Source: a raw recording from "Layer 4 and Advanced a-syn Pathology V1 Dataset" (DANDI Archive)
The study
The authors inject alpha-synuclein preformed fibrils, which seed Lewy-like aggregates, into mouse primary visual cortex (V1) and image neuronal calcium in vivo, in layer 4 at 3-6 months and, in Thy1-jRGECO1a mice, at an advanced stage (11-13 months).

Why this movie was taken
It is one of many runs collected to follow neuronal activity at the advanced stage; nobody chose it for what it shows. It is a spontaneous activity run in live mouse 1229, 12 months after injection; the file does not say whether fibrils or control. Two-photon imaging of jRGECO1a, a red calcium indicator in excitatory neurons, brighter when they fire; it does not label aggregates. Left: fluorescence, fixed contrast. Right: rise above baseline (dF/F against each pixel's 30th percentile), same field, black 0% to white +32%; fine speckle is noise, embossed edges are tissue motion. Clip 0 to 59.6 s, 150 frames about 0.4 s apart, from raw frames 368-967 of 3000 (10 per s); four raw frames averaged per frame, then rigid alignment and smoothing in time and space, so brief events are blurred. Scale not recorded; view may be rotated or mirrored.

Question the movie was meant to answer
What spontaneous calcium activity, if any, occurs in this field, where and when?

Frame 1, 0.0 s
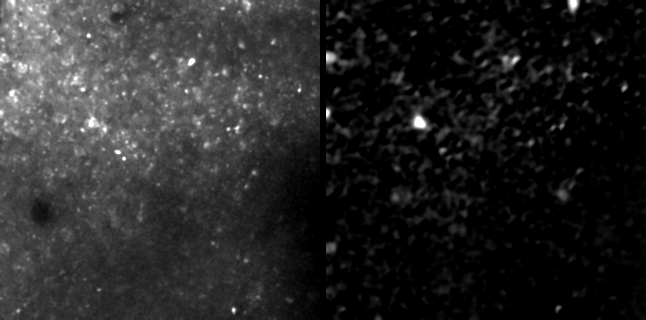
These are excitatory neurons of mouse visual cortex, packed into neuropil made of their dendrites and axons. When such a neuron fires, voltage-gated channels admit calcium, jRGECO1a binds it and brightens, and the signal then halves in roughly 0.1-0.4 s in mouse visual cortex (PMC6181368, PMC4846379) as calcium is pumped out. Averaging stretches this here, so what we see is a slowed readout of spiking, and a signal that stays high for seconds means continued firing. With no stimulus, firing should come from recurrent and long-range input and from the animal's behavioural state. The run asks how much of that activity this cortex shows 12 months after injection; whether the mouse received fibrils is not stated, and aggregates are unlabelled.

At the outset the population is mostly quiet, with a few sites already active. One compact, probably somatic site stands well above its own baseline and coincides with a bright body in the fluorescence view; others at the tissue's top and left margins are also raised, and a few fainter patches may be weakly active cells or noise. Many bright puncta show little rise, so their brightness does not mean firing: they may be unresponsive indicator held in lysosomes, known for jRGECO1a in this cortex (PMC4846379), indicator-rich processes, or lipofuscin in an old brain. The dark round gap is probably a blood vessel. The dim lower and right tissue may hide weak activity.

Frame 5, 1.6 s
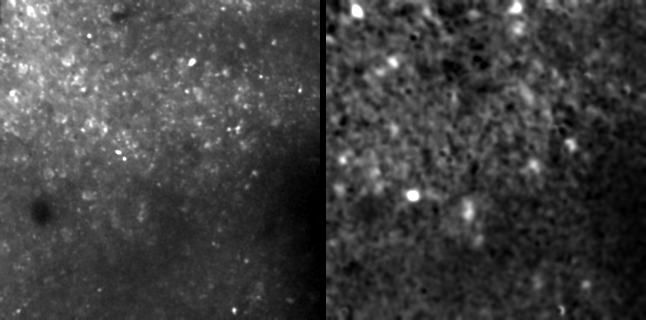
The network moves from sparse firing to a widespread, probably synchronised burst. Until 0.8 s the population stays quiet: the soma active at the start fades over about a second, as expected when spiking stops and calcium is pumped out. By 1.2 s jRGECO1a brightens diffusely through the neuropil while several compact, probably somatic sites rise, and by 1.6 s both are stronger, the neuropil by about 12% in 0.8 s. A cell near the presumed vessel goes from barely visible to the top of the scale in these last two steps, and others light up far apart, so different neurons are now active from those at 0.0 s.

The diffuse rise probably sums calcium in many dendrites and axons, plus out-of-focus cells, driven by shared recurrent or long-range input, perhaps a change in arousal. In mouse cortex such neuropil signals follow the local field potential (PMC9950142). The rise is weak over the dark gap, which fits a vessel. Movement is an unlikely cause: the tissue holds its position, and the bright puncta keep the same brightness above their surroundings, which a shift out of focus would change.

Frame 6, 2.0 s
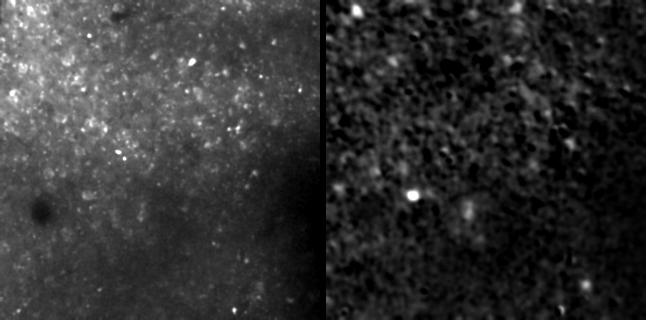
The population burst is ending: shared drive has probably dropped, and neurons are clearing their calcium. The diffuse neuropil rise falls back across much of the tissue within this 0.4 s step, and most of the compact sites raised at 1.6 s dim with it, so the collective episode lasted roughly a second. A fall this fast suits jRGECO1a, whose signal is known to halve within 0.1-0.4 s once spiking stops. Thin dendrites and axons are also known to clear calcium faster than somata because they have more membrane per volume, which could explain why local sites now outlast the background.

The cell near the presumed vessel stays at the top of the scale, so it may still be firing or may be decaying from a peak we cannot see. A cell far from it, in the dim lower tissue, rises a little further while its surroundings fall, so it probably spikes later than its neighbours. The bright puncta keep their contrast through the drop, so a brief focus shift is an unlikely cause; the unequal courses of single cells also argue for calcium.

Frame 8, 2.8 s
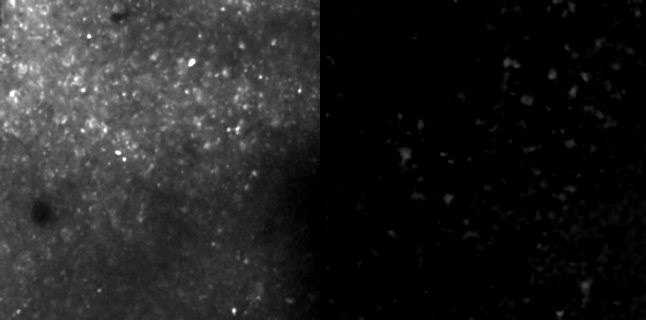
The burst's last active neurons are going quiet, with calcium removal now outpacing entry. The cell near the presumed vessel drops clearly by 2.4 s and is nearly gone at 2.8 s, so its spiking had probably stopped or slowed sharply around 2.0 s. The cell in the dim lower tissue stays raised at 2.4 s, then leaves only a faint, smeared trace, so its decay lags slightly.

Nearly all the neuropil also falls below baseline, erasing the fine speckle seen before the burst. That need not mean less than rest: the baseline is each place's 30th percentile over a minute of ongoing activity, so a population lull takes the whole field under it. The neuropil is about 12% dimmer than at 1.6 s, while the bright puncta keep their brightness above their surroundings and the view stays equally sharp. A collective lull, with shared input withdrawn, therefore fits better than an axial brain movement. The faint, irregular patches that remain, mostly toward the right, are not convincing new firing.

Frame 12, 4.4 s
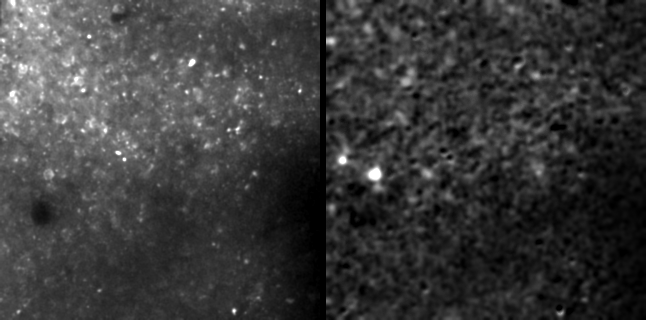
Single neurons fire strongly as the neuropil climbs out of its lull. A small site at the tissue margin, a soma or process that had joined the earlier burst, brightens in steps from 3.2 s, so it probably spikes repeatedly. A rounder neighbour near the presumed vessel is only moderate at 4.0 s but reaches the top of the scale by 4.4 s. A round body now stands out there in the fluorescence view, so this is probably a soma firing a strong burst; temporal smoothing may have spread its onset into 4.0 s. It lies well apart from the vessel-side cell of the earlier burst, so it is a different neuron. A weaker site far from the pair peaks around 3.6-4.0 s and then fades, so these cells are not rising in step.

The rest of the tissue climbs gradually to well above baseline, with one corner lagging, and by 4.4 s is most of the way back to the level of the first burst. It takes over a second where the burst took less, so shared activity is probably rebuilding rather than arriving as one volley. Paired dark and light edges at bright puncta show a slight sideways shift, too small to brighten the whole field.

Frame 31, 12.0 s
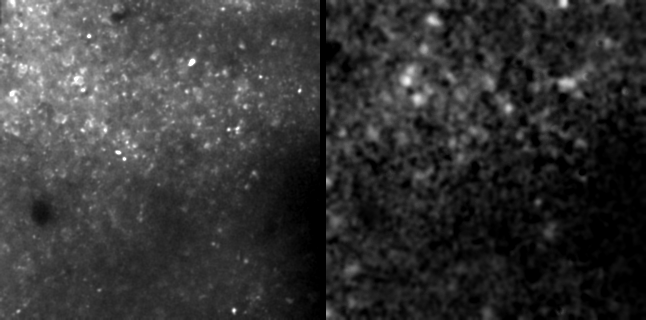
The population stays in an active phase, with small changing sets of neurons firing mostly out of step on top of a raised neuropil. The strong soma and its margin neighbour fade by 5.6 s, the soma with a weaker second rise near 6.0 s; it also sinks back into the tissue in fluorescence, which supports a real calcium transient. A cell at the edge of the presumed vessel is faint at 6.8 s, strong from 7.2 s, still raised near 11 s and back to a low level only at 12.0 s. About four seconds is far longer than one decay, so it probably spiked repeatedly.

At 8.0 s an irregular patch brightens far from the vessel, perhaps neighbouring cells or dendrites sharing input. The neuropil peaks again near 4.8 and 9.6 s, almost as high as in the burst at 1.6 s, and around 9.6 s more than a dozen scattered sites join, so shared input probably recruits cells again, more gently. Most have faded by 10.8 s. By 12.0 s neighbouring, probably somatic sites rise in the brightest tissue, alongside distant ones.

Embossed puncta mark small sideways shifts, so the faintest sites remain uncertain.

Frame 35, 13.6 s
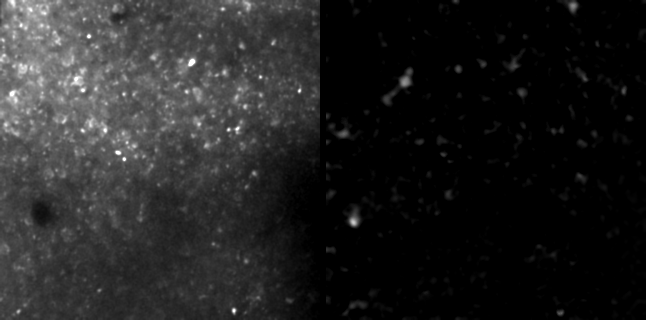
A few neurons fire together, then the whole population falls quiet. Of the neighbouring sites active at 12.0 s, one fades while another reaches the top of the scale by 12.4-12.8 s and drops sharply by 13.2 s. That out-of-step rise fits one neuron spiking as its neighbour goes quiet, though a dark edge beside it means slight movement may contribute.

At 12.8 s several bright sites line up across the tissue, one paired with a dark patch at a bright body. At least two of them had brightened on their own earlier, and the tissue moves as one piece at this moment, so separate cells recruited together fit better than a jerk during a few scan lines; their alignment is probably chance.

The vessel-edge cell, active until about 11 s, rises again at 12.8 s, strengthens at 13.2 s and stays raised at 13.6 s, when nearly everything else falls below baseline as at 2.8 s. The vessel itself stays in place and only this part of its border brightens, so the cell is probably firing. As before, the puncta keep their contrast as the neuropil dims, which points to a network lull. In the bright tissue a cell active at 12.0 s is rising again against it.

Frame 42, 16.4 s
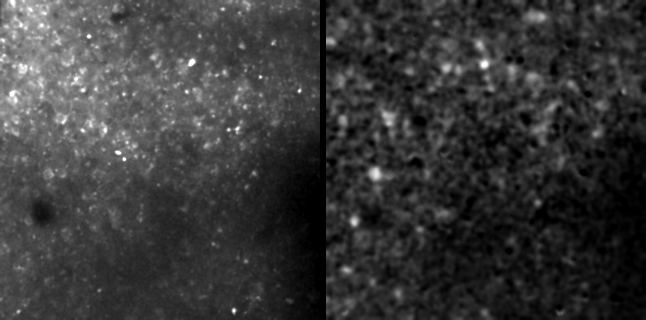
Individual neurons keep firing at different times through the lull and the network's return from it. In the bright tissue, the main member of the patches linked at 13.6 s strengthens at 14.0 s while almost everything else falls further. It then weakens by 14.4 s and is gone by 15.2 s, and its bright body has faded in fluorescence by 16.4 s. It lies where a cell fired at 12.0 s, so this is probably one soma firing again, with its own drive while its neighbours are silent.

By 15.2 s another site shows short extensions, perhaps a soma and its proximal dendrites; it has faded by 16.0 s. A probable soma near the vessel flares at 16.4 s, where a round body stands out, at the place of the soma that burst at 4.4 s, so that neuron has probably fired a second burst. The vessel-edge cell, weak by 14.0 s, is raised again.

The neuropil climbs back from 15.2 s, unevenly across the field, by about 9% in little more than a second. With puncta unchanged, this is probably shared activity rebuilding rather than tissue returning to focus.

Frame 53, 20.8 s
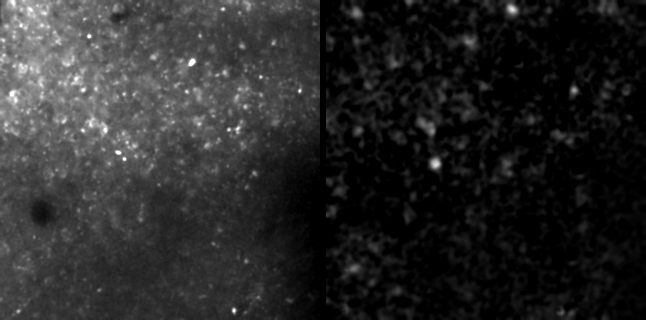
A few neurons keep firing in turn, then a broad rise passes through the tissue. The probable soma near the vessel stays strong at 17.2 s and is gone by 18.0 s, and its round body sinks back in fluorescence, which supports a real burst and decay. The vessel-edge cell holds until about 19.6 s, far longer than one decay, so it is probably spiking repeatedly. Two sites in the bright tissue rise by 17.2 s, but only one lasts to 18.4 s, while another peaks then: separate firing, not a shared burst.

From 18.8 to 20.0 s the neuropil holds a plateau as high as the peak at 1.6 s and longer, with scattered sites active, so shared input is probably sustained for more than a second. By 20.8 s most of the field falls below baseline, as after the first burst. The puncta keep their contrast, so this is probably network activity followed by a lull, a sequence recurrent circuits are known to produce without any stimulus. One compact site, faint at 19.2 s, strengthens through this drop, making it the best firing candidate now.

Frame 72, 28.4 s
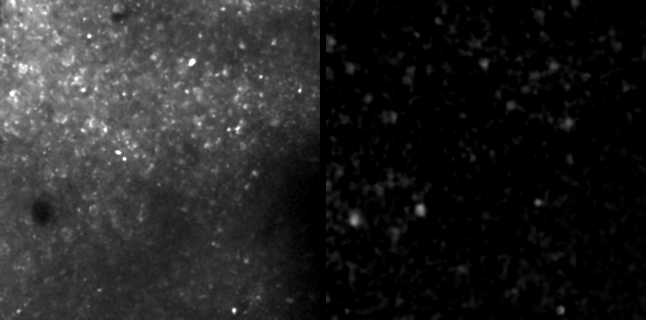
The population passes through its deepest lull, then two modest shared rises and another quiet spell. The compact site that was rising at 20.8 s has gone by 22.0 s, but other cells fire into the lull: at 21.2-22.0 s the soma that was active at 0.0 s brightens again, with a few separate sites, while the neuropil around them sits below baseline. Those neurons clearly do not need the shared drive. Another, probably a soma, is strong at 23.2 s and gone by 24.8 s.

The neuropil recovers to a small peak near 24 s, and at 26.0 s it rises again across the field as several well-separated sites brighten sharply, with the presumed vessel left dark. Shared input, perhaps an arousal change, could recruit these cells together. Dark spots at puncta show a slight sideways shift, but not one that would lift the whole field. By 27.2 s most of the rise has collapsed, and at 28.4 s most tissue is below baseline, so rises followed by lulls are becoming this network's habit.

The vessel-edge cell is raised from about 24 to 27.2 s and again at 28.4 s, through both swings, suggesting repeated spiking. A probable cell nearby is newly raised at 28.4 s.

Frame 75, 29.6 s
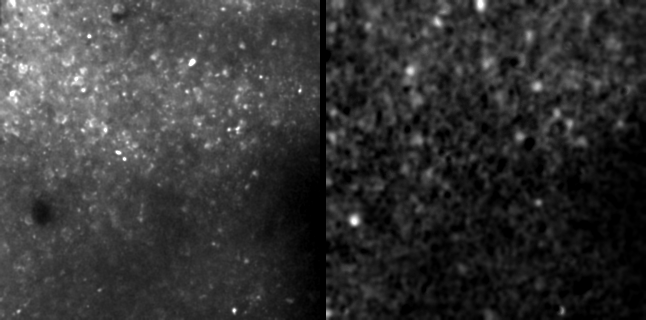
The population is leaving the quiet phase with individual neurons probably firing one after another under a returning neuropil signal. The probable cell near the presumed vessel holds to 28.8 s, weakens by 29.2 s and is nearly gone by 29.6 s, while its faint round body sinks back in fluorescence, as expected when spiking stops and calcium is cleared. In the bright tissue one compact site peaks at 28.8 s and then weakens, another is clear by 29.2 s and persists, and a third flares only at 29.6 s. A site at the tissue margin also rises from 29.2 s to the top of the scale.

The neuropil climbs gradually and unevenly, with the dim tissue lagging, to about 7% above its level at 28.4 s. Puncta keep their contrast, so this is probably shared activity returning rather than refocusing. A raised site paired with a dark patch may still be displacement. The vessel-edge cell strengthens through this recovery to nearly half again its baseline brightness; the vessel has not moved and its opposite wall does not change, so repeated spiking is the better reading.

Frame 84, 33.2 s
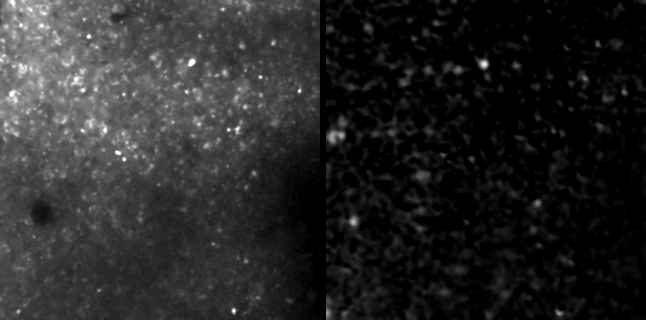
Individual neurons keep firing in turn, and one produces the strongest local transient of this stretch before the population goes quiet again. In the bright tissue one compact site rises from 30.4 s and peaks at 31.2 s; by 32.0 s its immediate neighbour is up instead and is fading by 32.8 s, so these adjacent, probably somatic sites seem to fire at different times.

At 32.0 s another cell goes nearly 60% above baseline, and a bright body appears there in fluorescence, fitting a soma that fired an intense burst, at a place already active at 12.0 and 14.0 s. It is still strong at 32.8 s but almost gone from both views at 33.2 s. In Thy1-jRGECO1a neurons the signal can halve within 0.2 s (PMC6181368), so clearance after spiking stops explains this fall. A modest diffuse rise at 32.0 s again preceded the drop of the field, probably a lull.

Three sites hold through the darkening: one at the margin, one that had strengthened by 32.8 s, and the vessel-edge cell, which only dips near 31.2 s before rising again.

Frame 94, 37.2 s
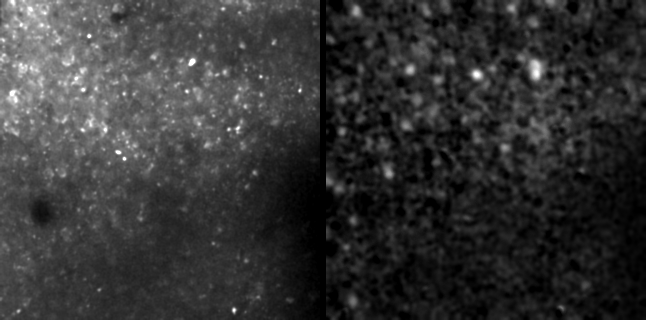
Neurons keep firing in turn, first during a lull of the network and then as it recovers. At 34.0-34.4 s a bright, tapering body appears in the bright tissue in both views while its surroundings stay dark. It is the soma seen at 0.0 and 21.6 s, perhaps pyramidal from its shape, firing another burst, and again while the neuropil is low. It is nearly gone by 35.2 s, as calcium is cleared. A cell in the dim tissue peaks at 34.4 s, weakens by 35.2 s and then fades. The margin and bright-tissue candidates from 33.2 s fade by 34.4 s.

From 35.2 s the neuropil recovers. A margin site stays strong through 36.4 s, probably by repeated spiking, and the vessel-edge cell flares again at 36.0-36.4 s. By 37.2 s activity has moved: a site that had grown stepwise is now strong and two-lobed, perhaps adjacent cells or a soma with its dendrite, and another site has just become bright. A dark spot at a nearby bright body shrinks as the two-lobed site strengthens, which favours calcium over displacement. Diffuse neuropil brightening, mainly in the bright tissue, probably reflects shared input, since the puncta do not sharpen with it.

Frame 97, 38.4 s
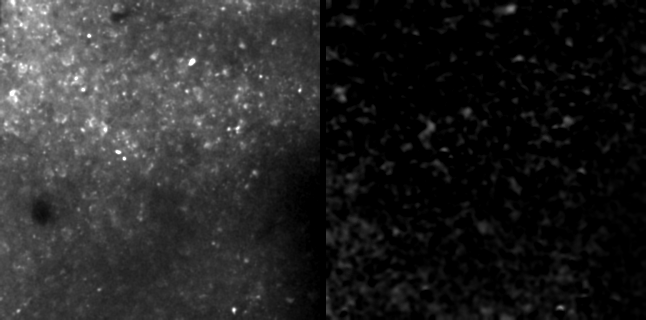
The active neurons go quiet and the neuropil falls with them. The two-lobed site has already sunk to a weak patch by 37.6 s, while much of the bright tissue is still near baseline and the compact site beside it remains fairly strong. This unequal fading fits one cell, or an adjacent pair, stopping its spiking and clearing calcium first. The compact site is faint by 38.0 s and gone by 38.4 s, a pace that calcium clearance alone can explain.

The diffuse neuropil rise outlasts the two-lobed site at 37.6 s, then collapses, repeating the earlier rise-then-drop pattern. By 38.4 s the bright tissue has fallen about 6%, the dim lower tissue about half as much. The brain does shift slightly here, and puncta in part of the bright tissue dim a little, so movement muddies single sites. It would not by itself darken neuropil over the whole field, so a lull of uneven depth remains the better account. The faint curved trace in the bright tissue could be a process, but with thin displaced edges at nearby puncta, it is not convincing firing.

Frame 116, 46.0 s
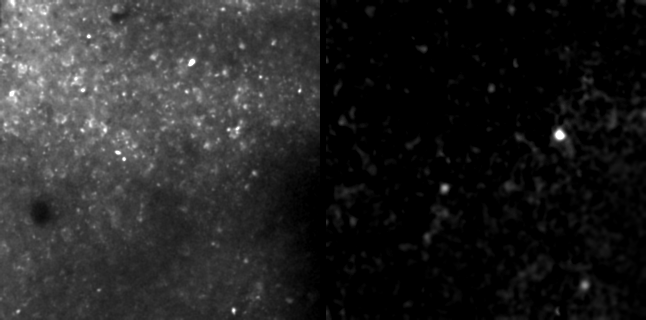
Individual neurons keep firing out of step through two lulls and a diffuse rise between them. At 40.8 s three separate, probably somatic sites brighten while most of the field stays below baseline; all have faded by 42.4 s, consistent with brief firing.

From 42.8 s the neuropil rises across much of the field, and by 44.8 s several distant compact sites join, including in the dim tissue, as shared input recruits them. By 46.0 s the rise has collapsed, repeating the earlier rise-then-drop; puncta stay unchanged, so this is probably another lull.

One site in the bright tissue fires in two episodes. It rises to about 40% above baseline at 40.0-40.4 s, returns to baseline at 41.2-42.0 s, is strong again by 42.8 s and reaches 70% at 46.0 s as its surroundings darken. A neuron spiking repeatedly fits best; the tissue moves too little for displaced puncta to give so large a rise. A cell in the dim tissue, briefly raised at 40.0 s, peaks at 44.8 s and fades more slowly than the field, while another site near mid-field has newly risen.

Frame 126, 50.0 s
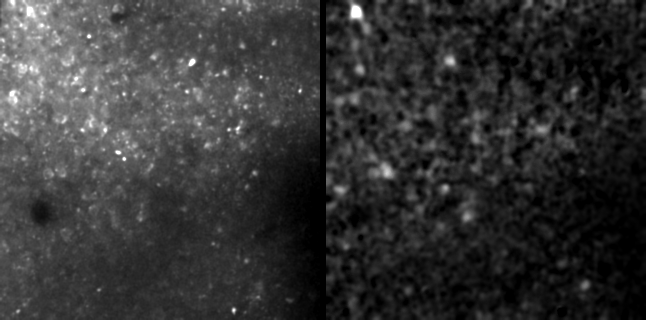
Individual neurons keep firing in turn, at least one of them twice, as the network passes through another diffuse rise and lull and then becomes active again. The strong site in the bright tissue weakens by 47.2 s, while neuropil signal and scattered compact sites rise. By 48.0 s that diffuse rise is falling and different sites are raised, so activity has moved rather than simply faded; most tissue is below baseline by 48.8 s.

The mid-field site, noted at 46.0 s, stays raised through 47.2 s, fades by 48.0 s and returns at the same place at 49.2 s while its surroundings remain dark. These are probably two separate bursts from one neuron, which had also joined the rise at 26 s.

By 50.0 s a margin site reaches the top of the scale, with a brighter body in fluorescence, fitting intense firing. The same place had brightened with the neuropil at 1.6 and 20 s, as if this cell is readily recruited by shared input. A lower bright-tissue site strengthens after lingering through the drop. The simultaneous neuropil rise probably reflects that shared input.

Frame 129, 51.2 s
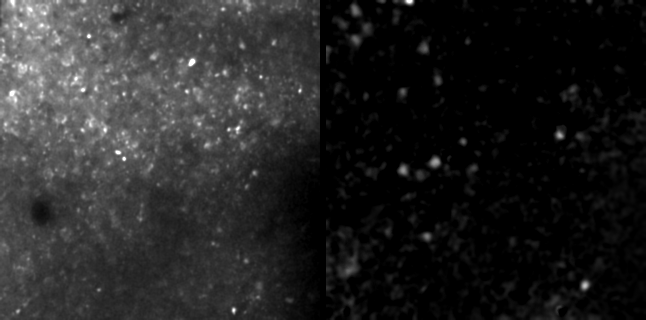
Individual neurons keep taking turns firing while the diffuse neuropil rise collapses again. The margin cell stays at the top of the scale through 50.8 s, then drops to a weak patch by 51.2 s as its bright body fades in fluorescence. Its spiking has probably stopped, and so quick a fall is within jRGECO1a's known decay.

In the lower bright tissue, the site active at 50.0 s fades over about a second, slower than clearance alone, so its firing probably tapered, while a close neighbour strengthens by 51.2 s. A third site there rises from 50.4 s and holds; it adjoins bright puncta, so displacement may contribute. A compact site in the dim tissue strengthens throughout, and one at another margin flares by 51.2 s. Both are good firing candidates because they strengthen against the general fall, and the bright-tissue site that was strongest at 46.0 s is rising again too.

The drop begins on one side of the bright tissue and spreads, sparing some speckle in the dim tissue. Puncta change little beside the neuropil, so this is probably shared drive lapsing a little earlier in some parts of the network than in others.

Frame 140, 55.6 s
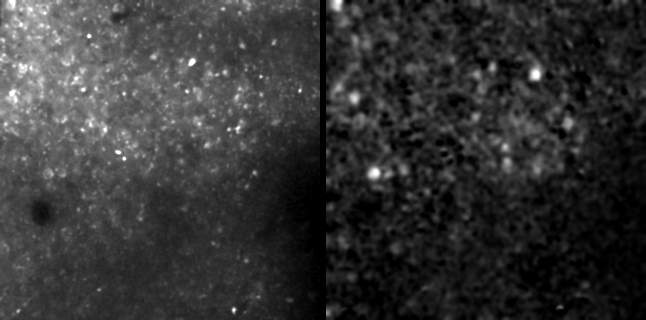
Individual neurons keep taking turns firing, and two probably fire twice, while the diffuse signal rises, collapses and rises again. The cell in the dim lower tissue stays strong through 52.8 s and is nearly gone by 53.6 s even as the surrounding neuropil brightens, so its spiking has probably stopped and its calcium been cleared.

In the bright tissue a soma emerges at 53.6 s and reaches the top of the scale at 54.0 s as the field darkens. Short branches extend from it, probably proximal dendrites, which identifies it better than a lone spot could. It weakens by 54.8 s and is gone by 55.6 s. This is the soma that fired at 0.0, 21.6 and 34.0 s, so a single neuron has now burst four times, each time in a neuropil trough.

The soma near the vessel that burst at 4.4 and 16.4 s, raised at 52.0 s, and another cell in the upper tissue, raised at 52.8 s, are both strong again at 55.6 s. Neither strengthens during the 53.6 s rise, so they are not simply following the field. Their joint return with the neuropil probably reflects shared input.

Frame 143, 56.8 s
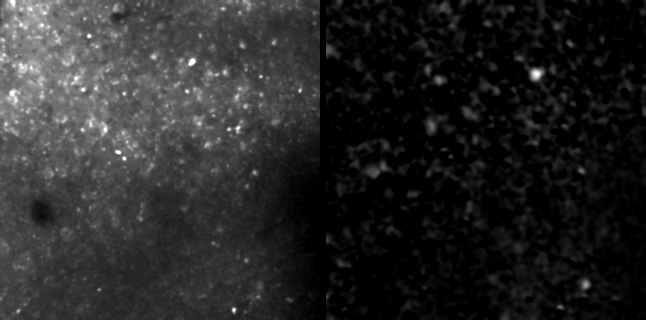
The two neurons that rose together at 55.6 s now part ways, as the diffuse neuropil signal collapses once more. The soma near the vessel weakens steadily from 56.0 s to a faint patch at 56.8 s, and its round body dims in fluorescence. That pace, about a second, is slower than clearance alone, so its firing probably tapered off. The upper-tissue cell stays near the top of the scale throughout, so it is probably still spiking. Their different courses suggest that any shared input started both but did not set how long each fired.

Two compact sites in the bright tissue emerge by 56.4 s, as others fade, and weaken by 56.8 s: brief firing is plausible. The cell in the dim lower tissue that fired until 52.8 s had flickered near 55.2 s and rises clearly at 56.8 s, while its surroundings lift slightly and the bright tissue falls sharply. Its return at the same place makes it a firing neuron rather than a trick of focus, and the opposite changes around it suggest that the lull is not shared equally across the network.

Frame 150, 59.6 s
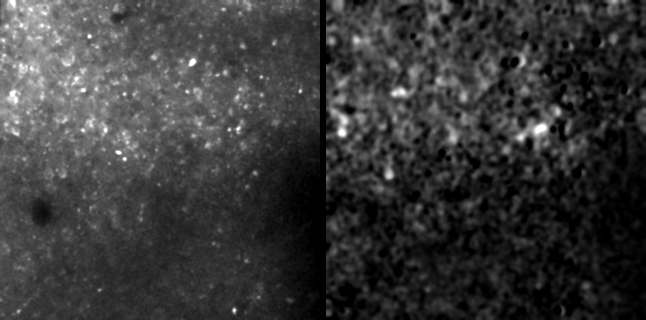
Individual neurons keep firing in turn through the trough and the recovery that ends the clip. The cell in the dim lower tissue holds through 57.6 s, then fades slowly over about two seconds while the field brightens, so its spiking probably dwindled rather than stopped. The upper-tissue cell falls to a faint trace by 57.2 s and is gone soon after, a speed that calcium clearance can account for once spiking stops.

By 58.4 s a compact margin site is strong and stays so to 59.6 s, which suggests repeated spiking; a site nearer the vessel rises with it, dips at 59.2 s and returns. An elongated patch in the bright tissue grows from 58.8 s to nearly half above baseline, though adjoining bright puncta make some displacement possible.

The neuropil and several sites rise together by 59.6 s, probably from shared input; dark spots at puncta show that the brain also shifts slightly sideways. Overall, this field shows sparse, mostly asynchronous firing riding on shared neuropil rises and lulls.

